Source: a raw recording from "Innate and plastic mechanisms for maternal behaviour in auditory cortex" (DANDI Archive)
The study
The authors image calcium in excitatory or inhibitory neurons of the auditory cortex of female mice during tones and pup distress calls, and ask how much of the cortex's sensitivity to calls is innate and how experience with pups and oxytocin shape it.

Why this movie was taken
It is one of many recordings made to compare neural responses across calls and stages of experience; it was not chosen for what it shows. This virgin female (C57BL/6) was co-housed with a mother and litter and imaged when she had just begun to retrieve pups. Two-photon imaging in vivo of a calcium indicator (type not recorded) in inhibitory neurons; a cell brightens as calcium rises with firing. Pup calls morphed in tempo (changed interval between syllables) were played; sound times are not stored. The session name lists calls j1a (non-prototypical) and 71b (prototypical); its numbers are not explained. One grey panel, 230 frames, about 0.26 s apart, 58.62 s, from raw frames 212-445 of 1220. A 5-frame (1.3 s) running mean and slight smoothing blur brief events; flickering grain is photon noise. Contrast is fixed; motion and bleaching are uncorrected. Scale not recorded; orientation may be rotated or mirrored.

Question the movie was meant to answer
Do inhibitory neurons change their calcium signal while tempo-morphed pup calls are played, and if so which cells and when?

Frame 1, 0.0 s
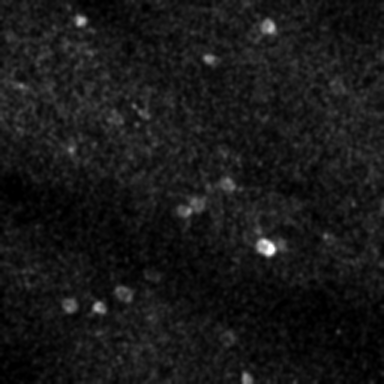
Inhibitory interneurons in this mouse's auditory cortex are being watched through a calcium indicator. They release GABA onto excitatory neurons and one another, and in sensory cortex generally they set how strongly and precisely in time a sound is encoded. When an interneuron fires, voltage-gated channels admit calcium and the indicator brightens, then decays over hundreds of milliseconds or longer as calcium is pumped out. Pup distress calls are syllable trains, and changing the interval between syllables tests how tightly this inhibition is tuned to call tempo in a female just beginning to retrieve pups.

About a dozen labelled somata lie scattered through dim neuropil, a sparseness that fits inhibitory cells, a minority in cortex; the unlabelled excitatory cells between them stay invisible. Several somata are rings around a darker centre, as expected of an indicator kept out of the nucleus. One cell far outshines the rest, including a faint neighbour touching it, but a single frame cannot separate recent firing from high indicator expression. Small bright spots and a short curved strand in the neuropil are probably dendrite or axon pieces crossing the focal plane. The darker bands may be shadows of overlying vessels. This frame is the baseline; no response can be judged yet.

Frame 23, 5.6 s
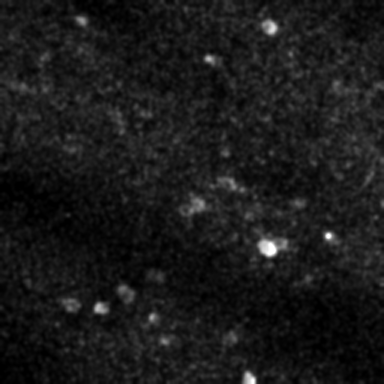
Inhibitory activity builds over these seconds, first in the neuropil, the mesh of fine interneuron dendrites and axons, and then in several somata. Between about 2 and 4.6 s the neuropil signal rises by roughly a third, and the right member of the central pair and the upper-right soma brighten with it by about a half. Cortical neuropil signal pools many processes and so follows population activity (PMC5519560). The tissue holds still during this rise, so shared input, from a call or from an arousal change, is the likelier cause.

Between 5.1 and 5.6 s a second set of cells joins. The compact spot beyond the brightest cell, barely visible at the start, becomes one of the brightest structures; the cell at the bottom border doubles; two small bodies below the lower-left cluster brighten; and the soma above the central pair, which had faded within the first second or two, returns as an elongated shape. Here the tissue does move: the somata begin sliding together by up to a tenth of a cell diameter. Some of this second wave may therefore be cells coming into focus rather than firing, and a decay over the next seconds would help decide. With no sound times, this cannot be called a call response.

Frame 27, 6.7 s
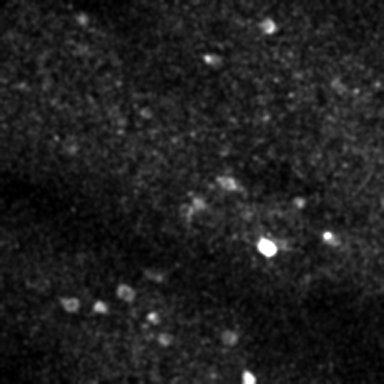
The interneuron population is now in a broad calcium rise. The elongated soma, the small soma between it and the brightest cell, the compact spot, the two small bodies below the lower-left cluster, the lower-left ring cell, the ring-shaped cell above the bottom border and the brightest cell all gain together. The neuropil climbs a further 15 to 30% by 6.7 s. Only a few cells stand apart: the one near the upper-left corner stays flat, and the brightest cell's neighbour slips back slightly after 6 s.

The tissue is moving at the same time, which complicates the reading. The somata are displaced most near 5.9 s, by about a tenth of a cell diameter, and much of that is undone by 6.7 s, yet the brightening carries on. A neuropil average over hundreds of processes should be little altered by a small depth change, so real calcium entry very probably contributes. In another recording of this field, however, the same faint somata appear together when the tissue moves, without a neuropil rise. Their emergence may thus be a depth change, or firing tied to the animal's own movement. The brightest cell fills to a largely saturated disc, so its true gain is hidden. An arousal or movement bout would explain both the shift and the activity; a call remains possible but cannot be tested.

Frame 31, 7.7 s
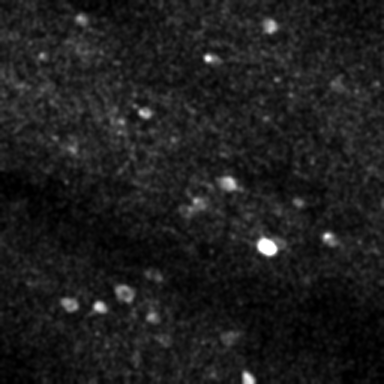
The population rise reaches its peak and begins to break up, with cells turning over at different moments. The neuropil is strongest at about 7 s, slightly later in the upper left than on the right, where it falls by a quarter by 7.7 s. The brightest cell, the elongated soma and the lower-left cells also crest near 7.2 to 7.4 s. The small soma near the brightest cell, the compact spot, the cell at the bottom border and the bodies below the lower-left cluster have already passed their maxima and are dimming.

One interneuron in the upper-left neuropil lags the rest. Barely visible at 6.7 s, it climbs steadily to a distinct small soma by 7.7 s, which would suit a spike train adding calcium faster than the cell can clear it, although the running mean stretches any sudden onset. Fine puncta and strands emerge around it, as dendrites or axons would if they shared its drive.

The spread of peak times over about a second is easier to explain with cells firing and clearing calcium at their own pace than with one common depth change. The tissue is still unsettled, though, so focus may add to individual changes. Nothing ties the bout to a call.

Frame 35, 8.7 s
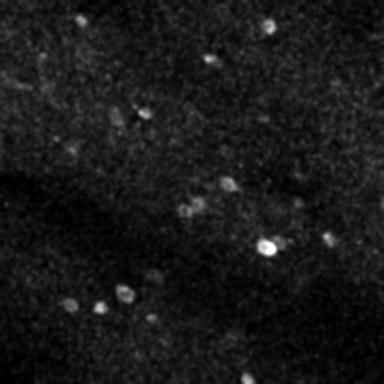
The interneurons lose signal together, as they would if a bout of firing had ended and calcium were being pumped out. Neuropil, brightest cell, elongated soma, compact spot, bottom-border cell and lower-left somata all fall between 7.7 and 8.7 s. As the brightest cell comes down from saturation its dark nucleus reappears, and the elongated soma dims until its own nucleus shows; in both, a falling cytoplasmic signal is enough to uncover a nucleus that excludes the indicator.

The tissue makes a second, smaller slide near 8.2 s, so focus could still sharpen or blur single cells. The left member of the central pair becomes a clearer ring, for example, and a faint elongated body comes up beside the upper-left candidate. A common fall over about a second nevertheless suits calcium clearance better than refocusing alone, which should brighten about as many cells as it dims.

The upper-left interneuron is the exception: it holds its signal through most of the second and shows a short process, probably a dendrite. It either keeps firing a little longer than the others or clears calcium more slowly. No link to a call can be made.

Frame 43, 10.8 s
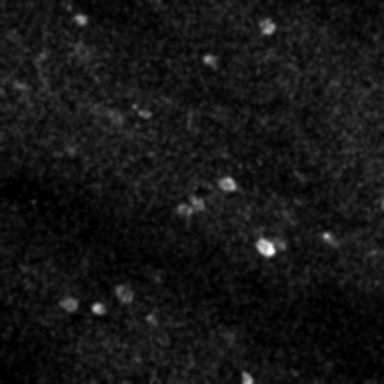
The upper-left interneuron loses about half its signal over these two seconds, the largest single-cell change here. The steady fade fits calcium clearance after the earlier rise, since many indicators decay over a second or so once firing stops. The faint elongated body beside it also fades, while the bead on its short process persists as the soma thins to a sliver, so some loss of focus cannot be excluded.

Other cells show a small second wave before they settle. The compact spot, the elongated soma above the central pair, the cell at the bottom border and the right member of the pair rise again by some 15 to 20% at 9.2 to 9.7 s, then decline. The interneuron near the upper-left corner, which took no part in the big rise, gains about 40% and peaks near 10 s. The tissue has almost returned to its starting position by then, so a brief renewed burst in part of the network is plausible. The neuropil keeps falling, most clearly after 9.2 s, so this was not another population-wide event. The lower-left ring cell simply dims. No coordinated response to a call is evident.

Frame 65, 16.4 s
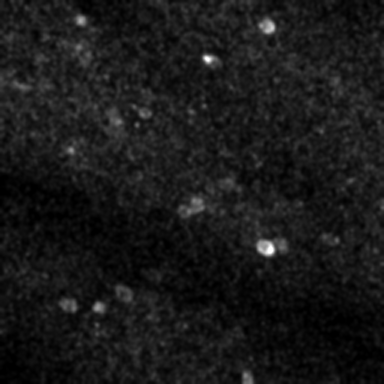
One interneuron at the top centre gives the best case yet for a rise in calcium. Its signal falls until about 13.6 s, then climbs within roughly two seconds well above its 10.8 s level and is still high at 16.4 s. A burst of spikes outpacing calcium clearance would fit, especially as the brightest cell and the lower-left cluster change much less. The brightest part sits at one edge of a dimmer body, however, so a process or second cell entering focus could also produce it.

The soma above the central pair and the compact spot lose most of their signal by about 13 s and do not recover. Both had appeared together near 5 s, so they may share either an activity episode now cleared or a depth that has moved away. As the top-centre cell rises, the upper-left neuropil brightens and the faded upper-left interneuron returns as a small ring. Shared input or arousal could do this, but the returning ring points partly to refocusing. No link to a call can be made.

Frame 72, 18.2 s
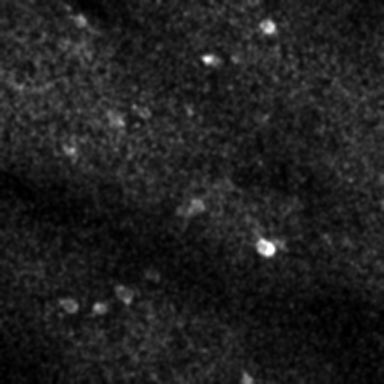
The whole inhibitory network appears to enter another bout of activity. The neuropil, the mesh of fine dendrites and axons between the somata, gains about a third by 18.2 s, in the upper left from about 17.4 s and in the right and lower parts of the field nearly as strongly. Diffuse calcium entry into many processes, driven by a call or by arousal, would do this; among striatal cholinergic interneurons, neuropil signal follows the cells' collective spiking (PMC6338468).

Some somata and larger processes rise with it: the upper-right soma and the brightest cell modestly, the elongated and small bodies in the upper-left neuropil by 40% or more. Others take no part, including the central pair's left member, the brightest cell's neighbour and the cell near the upper-left corner. Such selective participation is expected if interneuron types receive different drive. A thin curved strand in the upper-left neuropil and a process at the brightest cell's edge also become visible, as calcium-filled neurites would. The tissue is laterally still, so a focal shift is not needed to explain the pattern, though a small depth change cannot be ruled out.

The top-centre interneuron dips near 17 s, then rises again with the neuropil. The lower-left ring cell gains a bright spot at one end, possibly a process base. No call response can be established without sound times.

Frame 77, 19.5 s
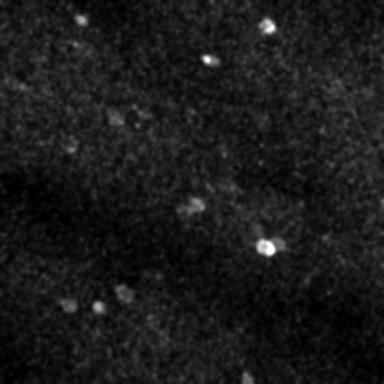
The activity bout ends locally before it ends elsewhere. The upper-left neuropil dims by more than a quarter between 18.2 and 19.5 s, while the right side hardly fades before 19 s. The small and elongated bodies embedded in the upper-left mesh fall with it, so calcium is probably being cleared from a local set of processes while processes elsewhere stay driven. Such a mesh averages over many neurites, so a small depth shift should alter its mean brightness far less than it alters a single soma.

The upper-right soma and the right member of the central pair keep their raised signal, in step with the neuropil on their side rather than with the upper left. The curved strand breaks up by 18.9 s and the process at the brightest cell's edge fades, as expected of fine neurites losing calcium. The brightest cell's neighbour returns as a clear rounded body, which could be a little firing or slightly better focus; the somata show no matching common movement.

The top-centre interneuron stays bright throughout, with its dimmer body clearer, so it has sustained firing or clears calcium slowly. No call response is established.

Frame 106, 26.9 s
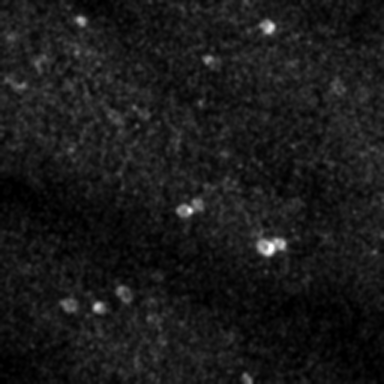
Two interneurons give the strongest single-cell evidence so far for a real calcium rise. The left member of the central pair stays dim through 25.6 s, then more than doubles to a bright ring around a dark nucleus by 26.9 s. The brightest cell's neighbour gains over half its signal in the same second or so, after a weaker gain near 24 s. A burst of spikes admitting calcium into the cytoplasm would fit. The left cell's partner, the upper-right soma and the lower-left cells change little as this happens, and the tissue is laterally still, so firing in selected cells is likelier than refocusing. Shared input to the two is possible, but two coincident rises do not show it.

Before that, the population continues its slow bouts. The neuropil rises again at about 20 and 24 s, and the upper-right interneuron brightens with it each time, by about half at 24 s, before falling back between. Its repeated agreement suggests it shares the drive that reaches the mesh, whether from sound or arousal.

The top-centre interneuron loses much of its signal by 20.7 s and stays dim through these later bouts, so its earlier brightness was neither a fixed structure nor locked to the neuropil; calcium clearance fits best. No call response is established.

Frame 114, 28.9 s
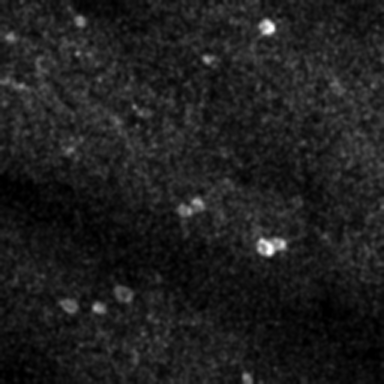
The two active interneurons fall and recover together, as separate bursts with calcium clearance between them would predict. The left member of the central pair and the brightest cell's neighbour both lose about a quarter to a third of their signal by 27.6 s, then both climb again to 28.4 s. After that they part: the neighbour goes on to a second peak near 28.9 s, at least as bright as the first, while the left cell declines. The matched dip and rebound supports a shared drive at first, though two coincidences remain thin evidence.

A larger population event then begins. The neuropil gains signal from about 28.2 s and is up by about half by 28.9 s, in the upper left, on the right and below. The upper-right soma rises with it by about 40%, and the left cell's partner and the small body in the upper-left mesh also gain, so part of the somatic population joins while other cells, such as the one near the upper-left corner and the lower-left round cell, do not. The somata show no common shift, so input to many dendrites, from sound or arousal, explains this better than refocusing. No call response is established.

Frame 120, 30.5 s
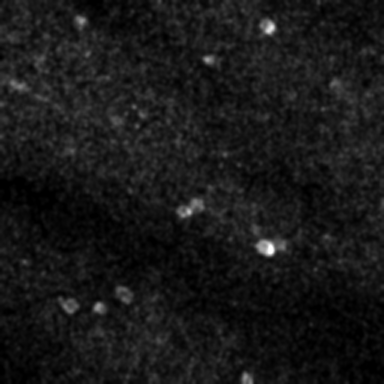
The population event crests and clears. Neuropil signal peaks near 29.2 to 29.4 s, about 60% above its level before the rise, stays high in the upper left until about 29.7 s and has lost most of the gain by 30.5 s. The upper-right soma follows the same course, falling by about a third from its 29.2 s peak, and the small and elongated bodies in the upper-left mesh fade too. A common fall over about a second suits calcium clearance after shared input has stopped.

The most independent cells are again the pair of earlier candidates. The brightest cell's neighbour loses nearly half its signal. The left member of the central pair is at its lowest near 29.7 s, while the network is still raised, and then brightens as the neuropil falls. It may have been held back by inhibition during the event, since interneurons contact one another, but its own separate input could do the same. Its partner dims along with the neuropil, so that change needs no link to the left cell.

The puncta ringing a dark, round space in the upper-left neuropil, present from the start, stand out more here. They could be inhibitory boutons around an unlabelled soma, but a small vessel is also possible. No call response is established.

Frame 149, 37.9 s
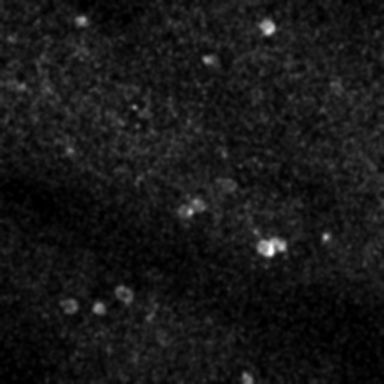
The brightest cell's neighbour and the left member of the central pair make the strongest case for firing here. The neighbour is dim at 34.6 s, more than doubles to a brilliant body at 36.3 s, loses about 40% by 37.6 s and is starting to rise again at 37.9 s. The brightest cell shows its dark nucleus at both 33.0 and 36.6 s, suggesting similar depths, yet the neighbour is far brighter the second time, so a burst of spikes followed by clearance is the better reading. The left cell of the pair peaks at about 32.5 s without the neighbour and at 36.3 s with it, then halves by 37.6 s, while its partner hardly changes. Two touching somata that differ this much are unlikely to be changing through depth alone.

The joint peak at 36.3 s coincides with a modest neuropil rise, so both cells may share an input that also reaches the mesh; the left cell's solo peak shows it has other drive as well.

The compact spot returns between 37.4 and 37.9 s, roughly doubling, and the elongated soma above the central pair becomes faintly clearer. Their repeated pairing fits a revisited depth, though co-activation is possible. The lower-left cells change little. No call response is established.

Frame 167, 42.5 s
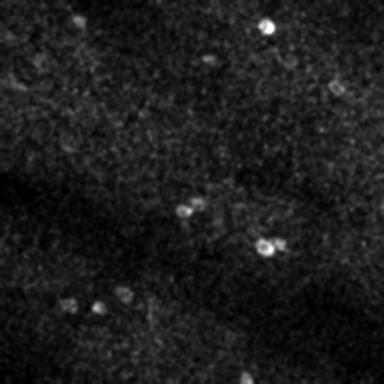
The inhibitory network builds a new bout in the last two seconds, led by the neuropil and the upper-right interneuron. Both are low at 39.9 s; by 42.5 s the right-hand neuropil has gained about half and the upper-right soma about two thirds, and the ring-shaped cell on the right sharpens with them. These two cells have tended to follow the neuropil, which suggests a shared drive from sound or arousal.

The brightest cell's neighbour does not simply fade. It peaks again at about 38.9 s, as brightly as at 36.3 s, drops by a third by 39.9 s, and returns to a lower peak near 41 s before dimming. Repeated rises about two and a half seconds apart, each partly cleared before the next, resemble successive spike bursts of declining strength. The left member of the central pair is low at 39.2 s, recovers briefly near 40.7 s and is bright again by 42.5 s, so the two cells are not locked to each other.

The compact spot and the elongated soma lose their small gain together by about 40 s; a tissue depth passing through focus or a shared episode of activity would look alike. A thin process, probably a dendrite or axon, lights up from a small body at the left edge at 41.0 to 41.7 s and then fades. No call response is established.

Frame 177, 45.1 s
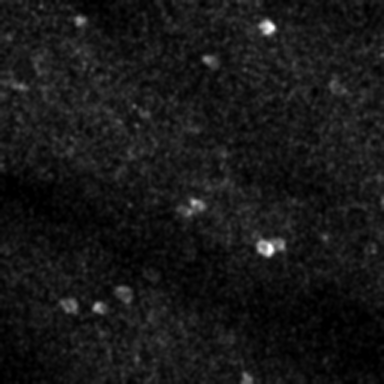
A population event peaks and collapses. Neuropil signal is highest at about 42.8 s across the field, and by 45.1 s the right-hand mesh has lost over a third. The upper-right interneuron reaches its brightest level of the movie so far near 43 s and falls by a quarter, and the ring-shaped cell on the right fades on the same schedule. Calcium clearance after shared input to these cells and processes accounts for this without any movement of the tissue, which is laterally still.

The left member of the central pair fires with the event, then drops out fast: it peaks at 43.0 s and loses more than 60% of its signal by 44.5 s. Its partner stays essentially level meanwhile, looking only more compact, so the pair are not exchanging signal and a shift in depth is a poor explanation for such a large one-sided loss. A short burst followed by clearance fits better.

The brightest cell's neighbour declines slowly through the event, and the lower-left cells hold steady, so participation remains selective. A small upper-left ring shows briefly at 43.0 to 43.8 s, and a thin process, probably a dendrite or axon, appears beside the right-hand ring cell near 43.8 s. Whether a call triggered the event cannot be told.

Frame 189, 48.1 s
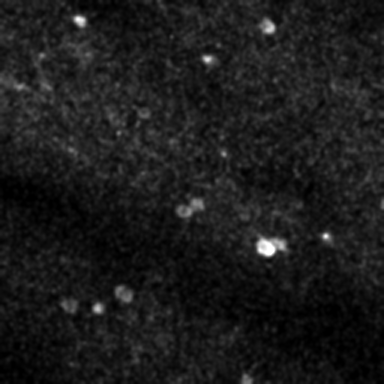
Several interneurons gain calcium in sequence, and the interneuron near the upper-left corner does so most abruptly. After more than 35 s near its resting level, it almost doubles between 47.6 and 48.1 s. The top-centre cell and the upper-left neuropil rise over the same half second, so a shared input to that part of the field, from a call or from arousal, is a reasonable guess. The right-hand neuropil has its own small rise earlier, near 47 s, and is not raised further by 48.1 s, so the new drive is local.

The compact spot beyond the brightest cell makes a slower, orderly gain, from faint at 46.1 s to bright at 48.1 s. Calcium accumulating during sustained firing could produce such a ramp, but the same spot has come and gone before. Only a small point emerges above the central pair this time, without a clear elongated soma, so their pairing is weaker than in earlier returns.

The brightest cell's neighbour rises by more than half by 48.1 s, and both members of the central pair gain modestly, so several somata change in one direction. The upper-right soma does not join, having faded since the last event. The tissue is laterally still, and selective firing explains these gains at least as well as refocusing. No call response is established.

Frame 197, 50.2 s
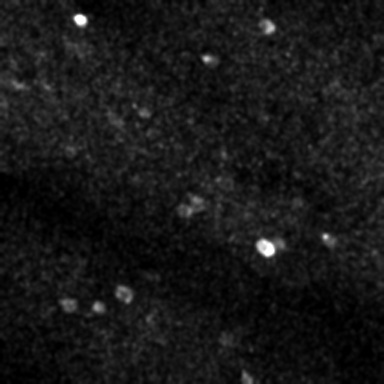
The interneuron near the upper-left corner carries its calcium rise to a peak at 49.2 s, about three times its resting level, and a long neurite lights up and fades in step with it. The soma's centre saturates, and by 50.2 s the cell has dropped by about a fifth, as clearance after a strong spike train would give.

The neurite, probably a dendrite or axon, runs from the upper-left neuropil toward the central pair. Its whole length emerges from about 48.1 to 48.4 s, peaks at 48.9 to 49.2 s and is gone by about 50.2 s; thick and thin parts keep time to within about a frame. Spikes or a spreading dendritic signal cross such a length in milliseconds, so simultaneous brightening is what calcium entry predicts. The upper-left neuropil, several puncta within it and the top-centre cell follow the same course, and the lower-left ring cell also gains. The right and lower neuropil barely change. A regional burst of inhibitory activity therefore fits best, with the tissue laterally still; a brief depth change cannot be fully excluded. Whether the neurite belongs to the corner cell cannot be seen.

Meanwhile the brightest cell's neighbour loses about half its signal, and the compact spot weakens as its adjoining body clears. No link to a call can be made.

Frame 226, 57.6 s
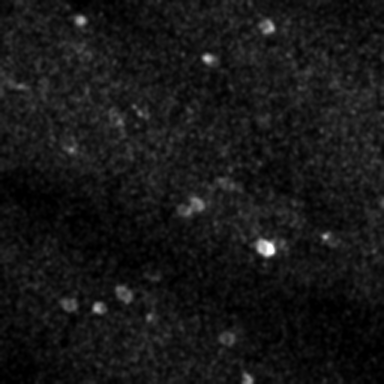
The interneuron near the upper-left corner completes its calcium transient, losing most of the remaining signal between 50.2 and 51.5 s and staying low until the last second. A sharp rise, a bright phase of about two seconds and a fall over a similar time resemble a spike burst followed by clearance. The lower-left left-hand and round cells change little over the same second, which makes this one of the movie's best candidates for real firing.

A different set of cells then rises together while the neuropil stays almost flat. The elongated soma above the central pair, the compact spot, the small upper-left soma, the top-centre cell, the right member of the central pair and the ring-shaped cell above the bottom border all gain and peak or plateau near 53 to 54 s; most have dimmed by 56.3 s, and the small upper-left soma breaks up into puncta from 55.0 s. Much of this set also appeared in the bout at 5 to 8 s. In another recording of this field the same faint somata emerge together when the tissue shifts, so a revisited depth is the leading explanation. Here the somata barely move sideways, however, and co-activation of a particular interneuron group, without the general drive that raises the neuropil, remains possible. No call response is established.

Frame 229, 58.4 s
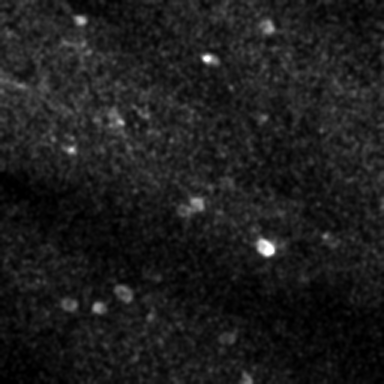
A regional burst of inhibitory activity starts in the upper left in the last 0.8 s. The neuropil there gains about two thirds, against only about 15% on the right. Two compact bodies within it roughly double, finer puncta brighten, and a strand extends to the left edge. Diffuse synaptic input, from a call or from arousal, could bring calcium into many processes at once; a change this large in a region-wide average is hard to produce by refocusing.

The top-centre interneuron joins, rising by about half, as it did with this neuropil near 18 s and 49 s, although it has also risen without it, near 54 s. The right member of the central pair and the cell near the upper-left corner gain more modestly. The ring-shaped cell above the bottom border and the compact spot fade over the same second, so the drive does not reach every cell, and some depth change may contribute to those two. The clip ends before any decay could be seen.

Over the whole movie the inhibitory network passes through repeated bouts like this one, and a few interneurons, notably the one near the upper-left corner around 49 s, very probably fired. Without sound times, none of it can be assigned to the tempo-morphed calls.

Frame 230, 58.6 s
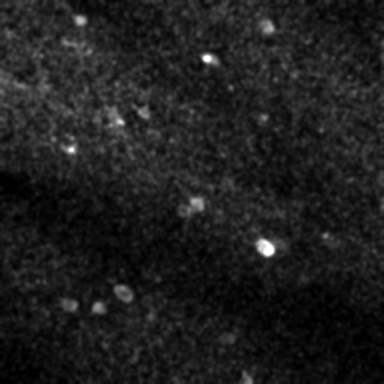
The upper-left burst is still growing as the clip ends. In the last quarter second the neuropil there gains a little more, the two compact bodies in it brighten further, especially the lower one, and the top-centre interneuron continues up. The newest recruit is the small upper-left interneuron seen near 8 s and 53 s: a loose group of puncta at 58.4 s, by 58.6 s it is a filled, angular soma with a short extension, and its signal has risen by about half.

Calcium entering during a few spikes can raise an indicator this fast, and its rise alongside the surrounding mesh points to shared local input. The change of outline would also suit a soma sliding into focus, so firing in this one cell is less certain than the regional rise around it. The last frames also average fewer recorded images and are noisier. Elsewhere the compact spot and the ring-shaped cell above the bottom border stay dim, so the burst remains regional. No decay can be observed and no call response is established.

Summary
Inhibitory interneurons release GABA onto excitatory cells and one another. In sensory cortex generally, this controls the strength and timing of sound responses. Spikes admit calcium and brighten the indicator; clearance dims it. Here the inhibitory network passes through repeated bouts, seen as rises of 30 to 70% in the neuropil mesh and in a subset of somata, peaking near 7, 18–20, 29, 43, 49 and 58 s, with smaller ones between. The first four raise the whole field; those at 49 and 58 s are largely confined to the upper left. The broadest, at 5–8 s, coincides with the only large tissue movement, about a tenth of a cell diameter, so an arousal or movement bout may lie behind it. Later the somata barely shift sideways. Some cells also have their own courses. The left cell of the central pair brightens repeatedly between 26 and 43 s. The brightest cell's neighbour does so near 27, 29, 36, 39, 41 and 48 s. The interneuron near the upper-left corner triples by 49.2 s and has lost most of this by 51.5 s, the clearest burst-like course. A set of faint somata, including the compact spot and the elongated soma, emerges together near 6 s and 54 s, probably in part through a change of depth.

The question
The movie answers this in part. Inhibitory neurons clearly change their calcium signal during the recording: the neuropil and cells such as the upper-right soma in network-wide bouts, and the upper-left corner cell (47.6–51.5 s), the brightest cell's neighbour and the left cell of the central pair (26–43 s) more individually. Whether any change followed a call is not answered, because sound times are missing, and tempo tuning cannot be judged. The bouts show no fixed rhythm that would betray regular sound delivery, and arousal or movement could drive them equally well. Depth shifts may mimic some single-cell changes, mainly at 5–9 and 52–56 s, and the running mean hides brief responses.

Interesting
First, cells differ in how they follow the neuropil. After 10 s the upper-right soma, the top-centre cell and the small upper-left body track it, while the neighbour and the left cell of the pair do not. They may be different interneuron types or receive different input. Confidence is moderate for the difference, low for the cause; cell-type labels with sound, pupil and running records would test it.

Second, much of the same set of faint somata emerges in the 6 s bout and near 54 s, and in another recording of this field it appears when the tissue shifts. Either depth changes reveal these cells, or they fire when the animal moves. In auditory cortex, behavioural state affects individual inhibitory neurons differently (PMC10216262). Confidence that the set recurs is high, in the cause low; a calcium-independent label with volumetric imaging and running records would separate the two.

Third, a long neurite lit up along its whole length at 48.4–50 s, in time with the corner cell and the upper-left neuropil. The simultaneity suggests calcium entry rather than a process drifting through focus, with moderate confidence. That it belongs to the corner cell has low confidence; a depth stack tracing the neurite would tell.

